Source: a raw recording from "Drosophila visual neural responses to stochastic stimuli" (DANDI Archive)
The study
The authors image neurons of the motion-detection circuit in the optic lobe of living fruit flies viewing visual stimuli. They alter ion channel expression in single cell types to ask how the timing of excitatory and inhibitory inputs sets the speed tuning of direction-selective T4 (light edges) and T5 (dark edges) cells.

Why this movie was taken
It is one of many recordings in the collection. Going by its label (T4T5_GC6f_Mi1), this female is a genetic control: Mi1 driver, no manipulation. T4 and T5 express GCaMP6f (brighter when calcium rises), imaged by two-photon at 930 nm. Left panel: fluorescence. Right panel: dF/F against each pixel's 25th percentile in the clip, black -58.7% to white +579.4%, dim pixels damped. The clip is the first 780 of 11199 raw frames, 4 averaged per frame: 195 frames about 0.31 s apart, 0 to 59.69 s, using the stated 13 Hz (the file header conflicts). The stimulus shown is not stored; scale unknown. Stored frames appear motion-corrected; 106 raw frames shifted by over 8 px were moved back, so black margins and jumps can be artefacts. Horizontal stripes or uniform flicker are probably stray stimulus light. No bleaching correction; 1 px smoothing.

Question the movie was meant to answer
Does calcium signal in T4 and T5 cells of this control fly change during the session, and if so where and when?

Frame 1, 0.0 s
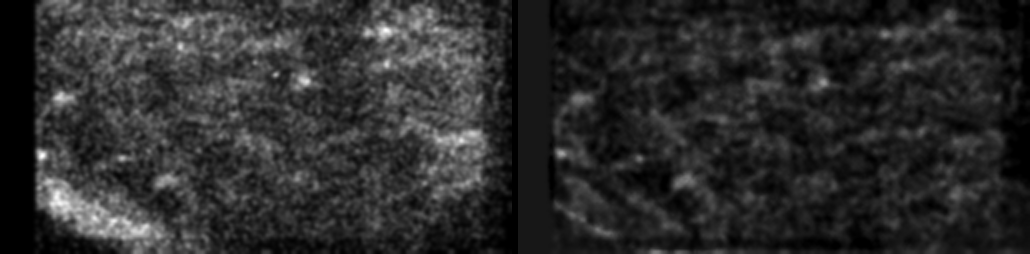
T4 and T5 cells turn the fly's photoreceptor signals into direction-selective motion signals. T4 dendrites in the medulla receive fast excitation from Mi1 and Tm3, plus slower or spatially offset input from Mi4, Mi9 and CT1; T5 dendrites in the lobula read Tm1, Tm2, Tm4, Tm9 and CT1. Other work shows that the relative timing of these inputs sets which direction and speed drive each cell, and that the axons sort by preferred direction into four lobula plate layers. The study alters channels in single cell types to shift that timing. Here Mi1 should be unmanipulated, so this fly supplies the normal reference.

At the start, most T4/T5 processes appear to be near resting calcium: GCaMP6f is dim and diffuse across the neuropil, and dF/F is low nearly everywhere. One dense band at the edge of the field has the strongest raw fluorescence but only modest dF/F, so its brightness mainly reflects packed, indicator-filled neurites, probably axon terminals or dendrites, rather than strong activity. A few small spots stand out in both panels and could be slightly active terminals or tissue movement. Layer identity, and whether T4 or T5 dominates, cannot be assigned from one frame.

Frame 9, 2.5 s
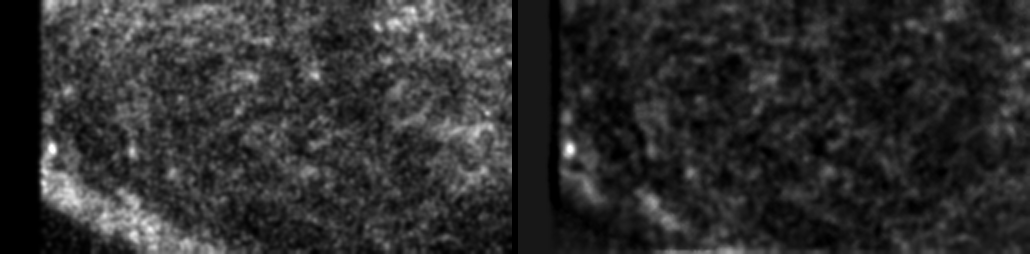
T4 and T5 cells stay close to resting calcium through these first 2.5 s. No layer or column group rises together, as would be expected if a moving edge drove many cells sharing a preferred direction. The uniform background, which extends beyond the tissue and may carry stray screen light, shows no step either, so probably no large edge crossed the screen.

Two small candidates remain. A compact spot beside the dense band, perhaps a varicosity or a neurite seen end-on, is bright from 0.3 to 1.5 s, dims and smears at 2.2 s, then is compact and bright again at 2.5 s. A second spot farther along the band is brightest at 0.3 s and has lost most of that excess by 0.9 s. GCaMP6f could follow calcium this fast, but the whole tissue is still settling: several other spots fade as the plane of focus changes, so movement is at least as likely. The raised dF/F along the band's inner margin is similarly suspect, since the band itself does not brighten steadily.

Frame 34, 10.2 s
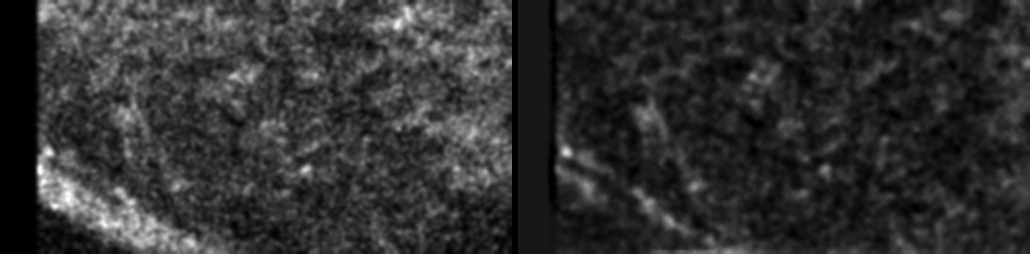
T4 and T5 cells still show no coordinated calcium response: from 2.5 to 10.2 s no layer or set of columns brightens together, and dF/F stays low across most of the neuropil. Either no effective motion reached these cells or their responses were too sparse or weak to detect.

The main change is a faint patch lying in the neuropil, off the inner side of the dense band. Its excess over the surrounding tissue grows steadily, roughly threefold between the first seconds and 10.2 s, and by then thin processes run from it toward the band. A stimulus-driven GCaMP6f transient would rise and fall within about a second, so slow drift of the brain through the focal plane probably explains this better, although slow calcium loading of the patch remains possible.

The compact spot at the band's inner corner stays mostly bright from 2.5 to 8.9 s, with brief dips, then weakens at 10.2 s. That persistence suits an indicator-rich or steadily calcium-loaded varicosity better than brief stimulus-driven transients.

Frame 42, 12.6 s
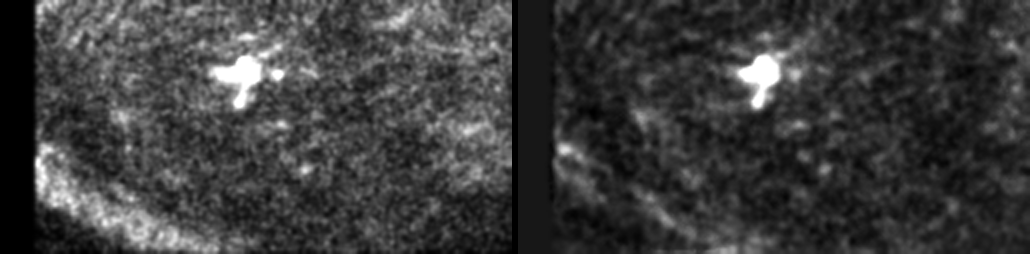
The first convincing calcium response appears: T4/T5 processes load strongly with calcium one site after another, in a sequence that travels across the neuropil away from the dense band. A compact varicosity, faintly visible before, flares at 11.7 s. At 12.0 s it is still bright and a patch beyond it is just as strong; by 12.3 s both have faded and a third group is rising. At 12.6 s that group is a lobed, branched arbor near the top of the dF/F scale, probably the terminals or dendrites of one or a few cells.

The uniform background climbs over the same seconds, even outside the tissue, probably as stray light from a brightening screen. The band gains little more than that background. The bursts themselves are too local for stray light and too ordered for drift. Calcium probably enters through voltage-gated channels as the cells depolarize. Since the optic lobe is retinotopic (PMC5582866), a light edge sweeping over neighbouring receptive fields is the likeliest driver, and T4 the likelier cell, though the label covers T5 too.

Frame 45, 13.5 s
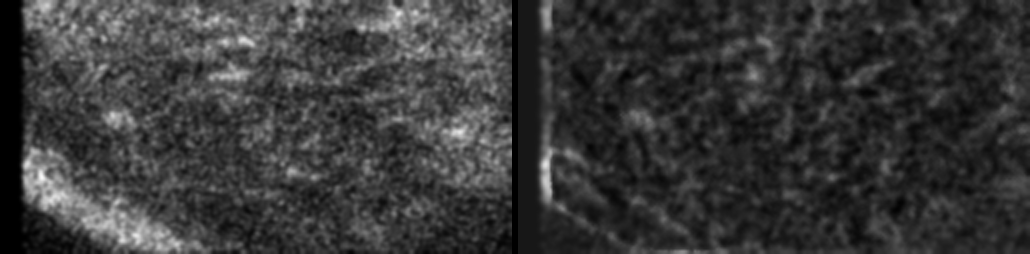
The active T4/T5 cells clear their calcium within about a second, and the response keeps moving as it ends. By 12.9 s the lobed arbor has dimmed enough to resolve into several separate varicosities, its lower branch has nearly gone dark, and two smaller groups just beyond it, farther from the dense band, have brightened. About a third of the total rise remains at 13.2 s, now centred on these farther processes, and only faint streaks are left at 13.5 s.

Such a decay suits GCaMP6f after a short depolarization, with pumps and exchangers probably removing calcium once channels close. The onward step extends the same one-way sequence, so the whole burst crossed the neuropil away from the band in about 1.5 s. That is what an edge passing over neighbouring receptive fields should do, and the background, which stays raised as the cells fall silent, fits a screen left bright behind it. The tissue jumps sideways at 13.5 s, so the last part of the fall, and the bright outline along the field margin and band, may partly be displacement.

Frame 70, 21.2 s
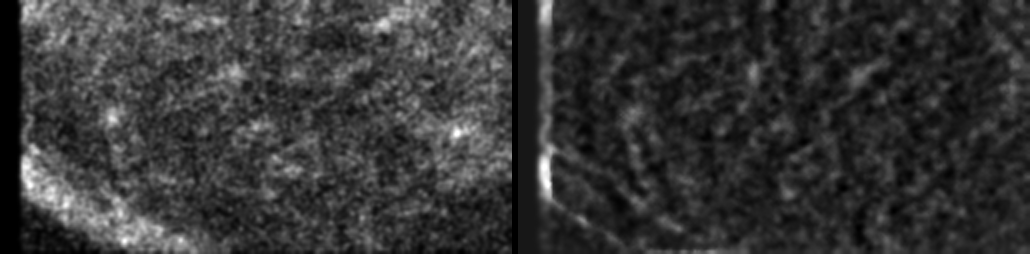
T4 and T5 cells return to near resting calcium after the burst at 12-13 s and stay there until 21.2 s. The arbor that flared does not light up again, and no layer or column group brightens together. The uniform background holds a raised plateau, easing only slightly after about 20 s. If that is stray screen light, the screen is bright but steady, and motion detectors are expected to stay quiet without a moving edge.

The clearest change is in the compact spot followed since the start, at the inner corner of the dense band, with a thin neurite at its side. It is indistinct at 14.8 s, bright in most frames from 15 to 19 s, and often weaker from 20.0 to 21.2 s, flickering throughout. Calcium in this one bouton could have fluctuated. However, the patch farther into the neuropil, now a compact varicosity, and the nearby fibres also change in sharpness, both spots being crisp at 18.8 s and blurred at 20.0 s, so movement through the focal plane is probably the main cause. The bright dF/F margin at 21.2 s returns with another sideways shift, so it is not evidence of activity.

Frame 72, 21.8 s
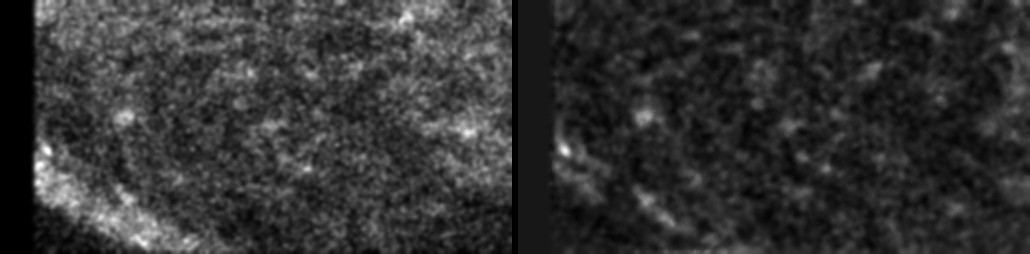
T4 and T5 cells show no clear new calcium response over these 0.6 s. The arbor that fired at 12-13 s stays dark, and no layer or column group rises together.

The one candidate is the original compact spot at the inner corner of the dense band. It is weak at 21.2 and 21.5 s, then compact and bright at 21.8 s, so its earlier dimming was not a lasting return to rest. A brief calcium rise in this bouton is possible, since GCaMP6f can brighten this quickly. However, the whole tissue slides sideways over the same frames, and a bright spot across the neuropil blurs at 21.5 s and partly sharpens again, so refocusing is at least as likely.

The varicosity that grew out of the faint neuropil patch gains dF/F while its raw fluorescence barely changes. This suggests that an indicator-rich process has moved over normally dim pixels. The patches along the band's inner margin probably have the same cause.

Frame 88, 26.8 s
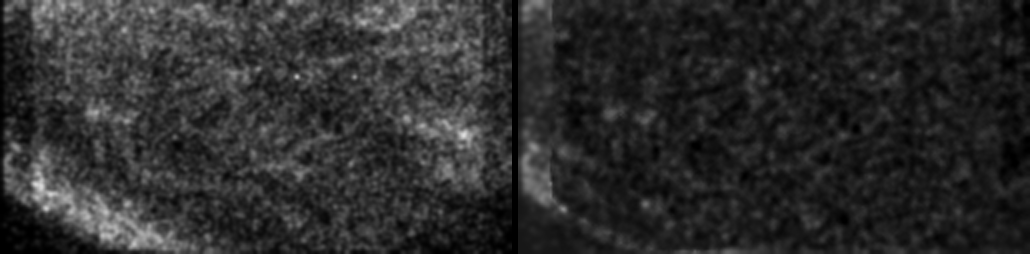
A second convincing calcium response crosses the neuropil: T4/T5 processes load and clear one group after another, again moving away from the dense band. Their sites are near rest at 23.4 s. At 23.7 s a band-side group rises; by 24.0 s a bright cluster beside it has taken over, and at 24.3 s the activity has shifted to varicosities farther on. Only weak traces, farther still, remain at 24.6-24.9 s. A separate varicosity near the margin opposite the band is bright from 23.7 to about 25.5 s, and the long-followed varicosity across the neuropil rises briefly at 24.0 s.

The cells probably depolarized briefly, opening voltage-gated calcium channels. The order repeats the direction of the 12-13 s burst, but now the uniform background is falling, from about 22 to 26 s, inside and outside the tissue. If this is stray screen light, a dark edge probably swept the same way, which would suit T5, though the shared label cannot confirm it. The dense band shows no matching rise.

The low dF/F and softened fibres at 26.8 s probably reflect averaging over a tissue jump, not a further fall in calcium.

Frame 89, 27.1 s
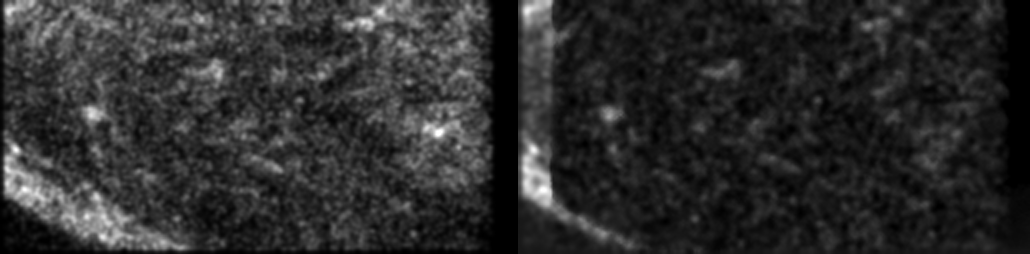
T4 and T5 cells show no convincing new calcium response over this 0.3 s. After the tissue jump the neurites are sharp again, but at a displaced position. At 26.8 s the compact varicosity in the neuropil near the dense band was smeared into two weak spots, and now it is one crisp varicosity. A bright varicosity across the neuropil also sharpens, and it gains little dF/F at its new position. This supports the earlier reading that the low dF/F at 26.8 s came from averaging over movement rather than from falling calcium.

The strongest dF/F rise lies at the end of the dense band and along the field margin, where displacement has carried indicator-rich neurites over normally dark pixels. The band's raw fluorescence does not rise to match, so its cells have probably not depolarized together.

A small lobed process in the upper neuropil is the best remaining candidate. It is modestly raised in both panels, but a faint trace was already there, so refocusing could explain it as well as a weak calcium rise.

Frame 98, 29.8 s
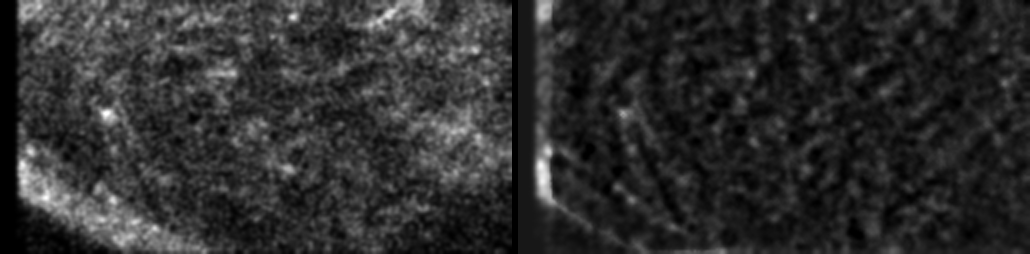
T4 and T5 cells stay near resting calcium through these 2.7 s: no arbor flares and fades as at 12-13 s or 24 s, and no layer or column group rises together.

The small lobed process left open at 27.1 s now looks like resting indicator. It holds a modest, slightly flickering dF/F until 29.5 s, then loses nearly all of it in one step at 29.8 s as the tissue slides sideways, while a faint trace remains in raw fluorescence. The compact varicosity beside the dense band behaves similarly, staying bright in raw fluorescence as its dF/F drops. Thin neurites running from it toward the band gain dF/F beside matching dark lines, a sign of displacement.

The varicosity across the neuropil alternates between crisp and smeared, weakens after 28.3 s, and is lost in diffuse signal at 29.8 s. Focus changes probably dominate, though a small calcium fall cannot be excluded.

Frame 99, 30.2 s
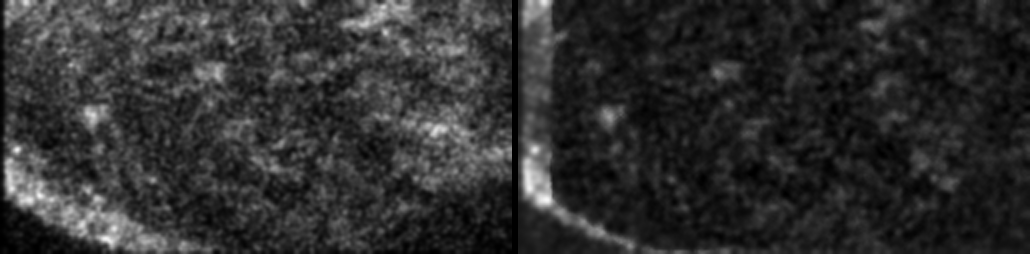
T4 and T5 cells show no convincing new calcium response over this 0.3 s; the tissue slides sideways again and carries resting, indicator-filled neurites to new positions. The dense band, the compact varicosity beside it and the small boutons on the band's inner margin all move together. The strong dF/F along the field margin and the band's outer edge is therefore displacement onto normally dark pixels, not terminals depolarizing together.

The compact varicosity spreads into a weaker, lobed shape as its dF/F patch broadens, which suits movement during averaging or a slight focal change better than calcium entry. The small lobed process in the upper neuropil regains modest dF/F with little change in raw fluorescence, supporting its reading as resting indicator. Across the neuropil, the varicosity lost at 29.8 s partly reappears with little dF/F, so that loss was probably defocus rather than falling calcium. Faint dF/F patches deeper in the neuropil are too weak to call responses.

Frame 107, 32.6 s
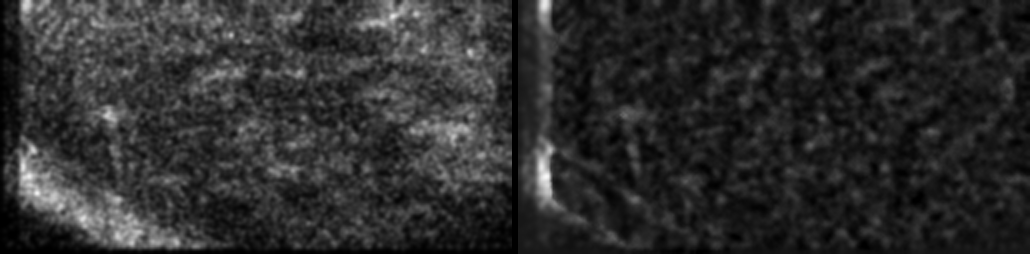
T4 and T5 cells show no convincing calcium response from 30.2 to 32.6 s. No arbor flares and clears, and no layer or column group rises together; what changes is which resting neurites lie in focus.

The compact varicosity near the dense band shows this best. At 30.5 s two thin neurites run from it toward the band. They are hard to see from 31.1 to 31.7 s, return at 32.0-32.3 s when the tissue is again displaced much as at 30.5 s, and only one is clear at 32.6 s. A small bouton at the end of the band and the lobed process in the upper neuropil also sharpen at 32.3 s and then fade. Because separate structures reappear together at the same tissue position, brain movement through the focal plane explains them better than calcium entry. The neurites also suggest that this varicosity is a branch point or a bouton on a fine process.

The narrower dF/F along the field margin at 32.6 s likewise follows displacement.

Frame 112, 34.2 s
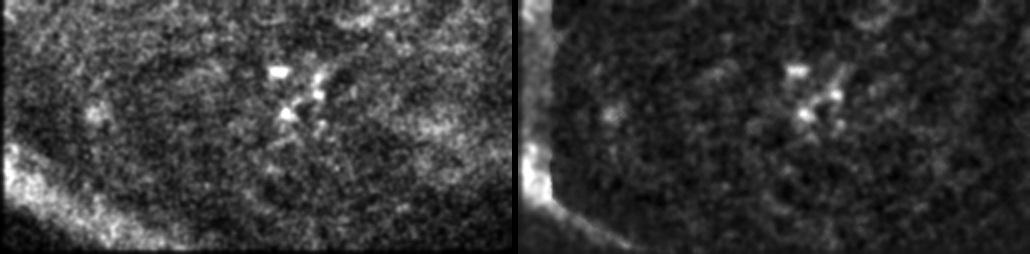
A third convincing calcium response begins: T4/T5 processes in the middle of the neuropil go from near rest to strongly calcium-loaded within about 0.3 s. Their site is quiet until 33.2 s and shows only weak spots and a faint diffuse rise at 33.5 s. By 33.8 s three varicosities are bright in both raw fluorescence and dF/F. At 34.2 s these first sites are weaker as a group, while a neighbouring varicosity nearer the dense band, at the end of a faint process already visible at 33.8 s, has become bright and fine links join it to the earlier group.

The cells probably depolarized briefly and opened voltage-gated calcium channels. The activity is moving toward the band, opposite to the 12-13 s and 24 s bursts. The uniform background steps up as it begins, so a light edge sweeping in the opposite direction is the likeliest driver, and oppositely tuned T4 cells are likely candidates. Uneven timing among one cell's branches could contribute. The dense band does not flare, and its dF/F margin still follows displacement.

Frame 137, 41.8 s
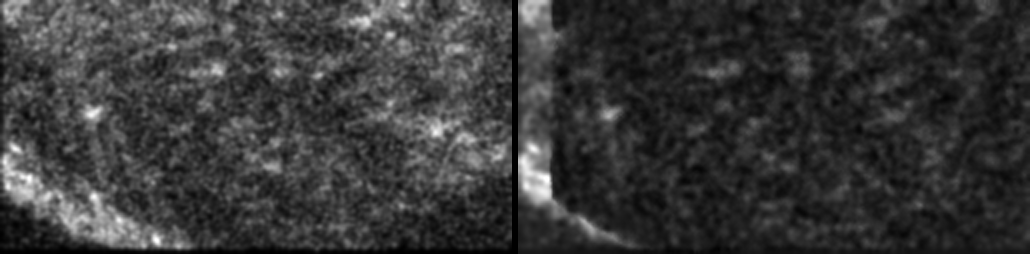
The third response carries on before it ends: T4/T5 processes keep firing in sequence toward the dense band, then clear. At 34.5 s the first varicosities have faded and two fainter groups nearer the band have risen. At 34.8 s these give way to a still closer set, including the same varicosity that led the 11.7 s burst. By 35.4 s all are back in the background. So the burst crossed the neuropil in about 1.5 s, opposite in direction to the first two. The varicosity shared by both directions may hold overlapping processes with opposite preferences, or a weakly selective one.

From 35.4 to 41.8 s, no arbor flares again and no group rises together, while the background stays raised and steady, as expected of a screen without a moving edge.

The compact varicosity near the band keeps brightening slowly, being especially strong at 40.9 s, but it blurs at 40.6 s and dims at 41.8 s. Gradual drift into focus probably explains this, though slow calcium loading is possible. Two weak spots near the upper burst sites at 41.8 s are more likely resting indicator.

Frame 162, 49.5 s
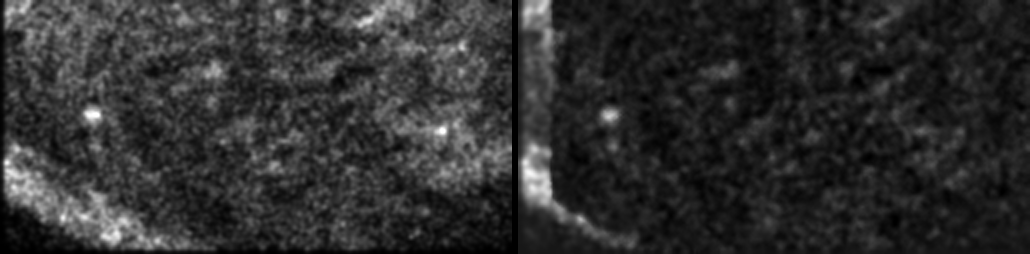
A fourth convincing calcium response crosses the neuropil and clears: T4/T5 processes fire in sequence toward the side where the dense band lies. Small spots at the margin opposite the band brighten at 45.8-46.2 s, perhaps the first sign, though refocusing could contribute. By 46.8 s about five varicosities stand out on the far side of the neuropil, with a weaker pair toward the middle. At 47.1 s the cluster's band-side members are strongest and a further process at the neuropil edge joins. Nearly all are gone by 48.0 s, leaving the long-followed varicosity, probably indicator-rich at rest.

The order matches the 34 s burst, but the uniform background is now falling, from about 46 to 50 s, inside and outside the tissue. A dark edge sweeping as the 34 s light edge did would explain both, and would suit T5. The cluster's dF/F is modest, perhaps because its baseline is already bright. The dense band does not flare, and the compact varicosity near it changes little, so general refocusing is unlikely.

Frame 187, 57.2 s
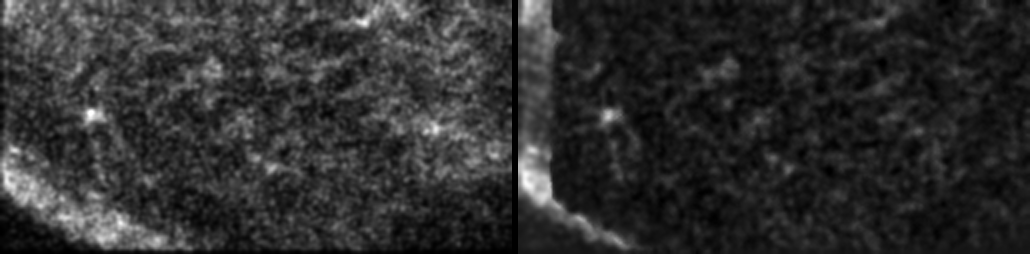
T4 and T5 cells stay near resting calcium from 49.5 to 57.2 s. The cluster that fired at about 47 s does not flare again, and no layer or column group rises together. The uniform background has settled to a low, steady level, so if it is stray screen light no edge is moving, and quiet motion detectors are what this predicts.

The long-followed varicosity across the neuropil is crisp at 49.5 s, weak at 50.8 s, compact again at 51.4 s, almost lost at about 56.3 s and partly back at 57.2 s, with little dF/F throughout. Such flickering suits refocusing of a resting, indicator-rich bouton better than calcium falling after the burst.

A small varicosity in the lower middle of the neuropil also flickers, weakly bright at 53.8 and 54.8 s, gone at 56.0 s and faintly back at 57.2 s. It is not new: it is the varicosity that led the 11.7 s burst and fired again at 34.8 s. Its flickers are far smaller than those responses, so resting indicator moving through focus is the likelier cause.

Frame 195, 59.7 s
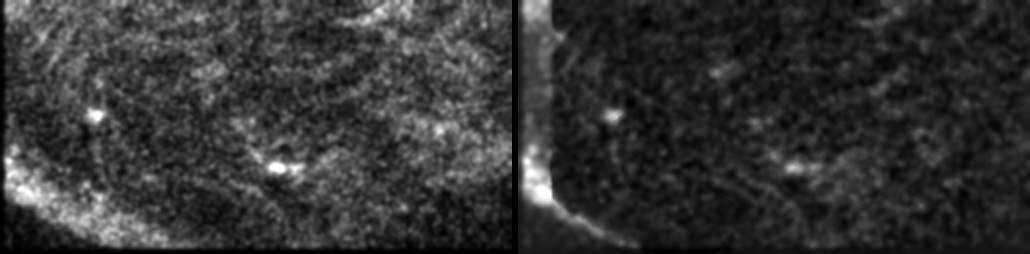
A fifth calcium response begins as the clip ends: T4/T5 processes in the lower middle of the neuropil brighten within about 0.3 s. The small varicosity there flickers weakly until 59.4 s, then by 59.7 s is about as bright above its surroundings as in its earlier bursts, together with an adjoining bouton and a short process leading toward the dense band. The cells probably depolarized and opened voltage-gated calcium channels.

This is the varicosity that led the 11.7 s burst, and the uniform background has again begun to climb, from about 57.5 s. A second light edge entering the same receptive fields is the likeliest driver. The decay is not recorded, and the dF/F rise is modest, probably because the displaced tissue now lies over pixels with a different baseline. Sharpening of thin neurites nearby may add a little. The dense band does not flare.

Over this minute, then, calcium changes in this control fly are brief and local, and they come when the background light changes, which makes motion of an edge their probable cause.

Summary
T4 and T5 cells compute motion direction by comparing inputs that arrive with different timing. T4 uses Mi1, Tm3, Mi4, Mi9 and CT1; T5 uses Tm1, Tm2, Tm4, Tm9 and CT1. When a cell depolarizes, calcium probably enters through voltage-gated channels and GCaMP6f brightens.

Over this minute most T4/T5 processes stayed near resting calcium. Small groups of varicosities and fine branches loaded briefly in five bursts: 11.7-13.2, 23.7-24.9, 33.5-34.8, about 46-47.4, and 59.7 s, when the clip ends. Each complete burst swept across the neuropil in about 1.5 s. The first two moved away from the dense band and the next two toward it. The bursts came as a uniform background, also present outside the tissue and probably stray screen light, rose (first, third, fifth) or fell (second, fourth). The dense band never convincingly flared. One varicosity near it brightened about fivefold over the minute, probably by drifting into focus. Brain movement, including a lasting sideways shift from 26.8 s, accounts for most other changes, such as the strong dF/F along the field margin.

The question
Yes: calcium changes, briefly, locally and in order. The 12.6 s frame shows the largest response, nearly gone by 13.5 s, and the 34.2 s frame shows linked varicosities bright in both panels at a site quiet at 33.2 s. The 24 and 47 s bursts are also convincing; the event at 59.7 s repeats the start of the first, but its decay is not recorded.

Motion is the probable cause. Four other control flies recorded the same way show activity near the same times, and in the two whose sweeps were easiest to compare the direction reverses just as here. The stimulus itself is still not stored, so this remains an inference. The label cannot separate T4 from T5, and the clip, which covers only 7% of the recording, cannot say how a control compares with manipulated flies.

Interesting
1. The bursts look like light and dark edges sweeping first one way, then the other: light, dark, then light and dark reversed, then light again. If so, T4 should carry bursts one, three and five, and T5 two and four. Confidence is fairly high that they follow the stimulus, moderate on the cell type. A stimulus log and separate T4 and T5 labels would test it.

2. The same varicosity fired at 11.7, 34.8 and 59.7 s, during sweeps of opposite direction but each time as light increased. It may hold overlapping T4 processes with opposite preferences, or one weakly selective process. I am confident of the repeat, not of the reason. Sparse labelling with edges in several directions should tell.

3. The dense band rose by at most a few percent beyond the background, while a similar-looking band in another Mi1-driver control flared during the light-increase bursts. It may hold axon bundles or packed terminals whose cells were not driven in this plane. Confidence is moderate that it lacks a large shared response here, low on its identity. A calcium-insensitive second label and layer markers would test it.

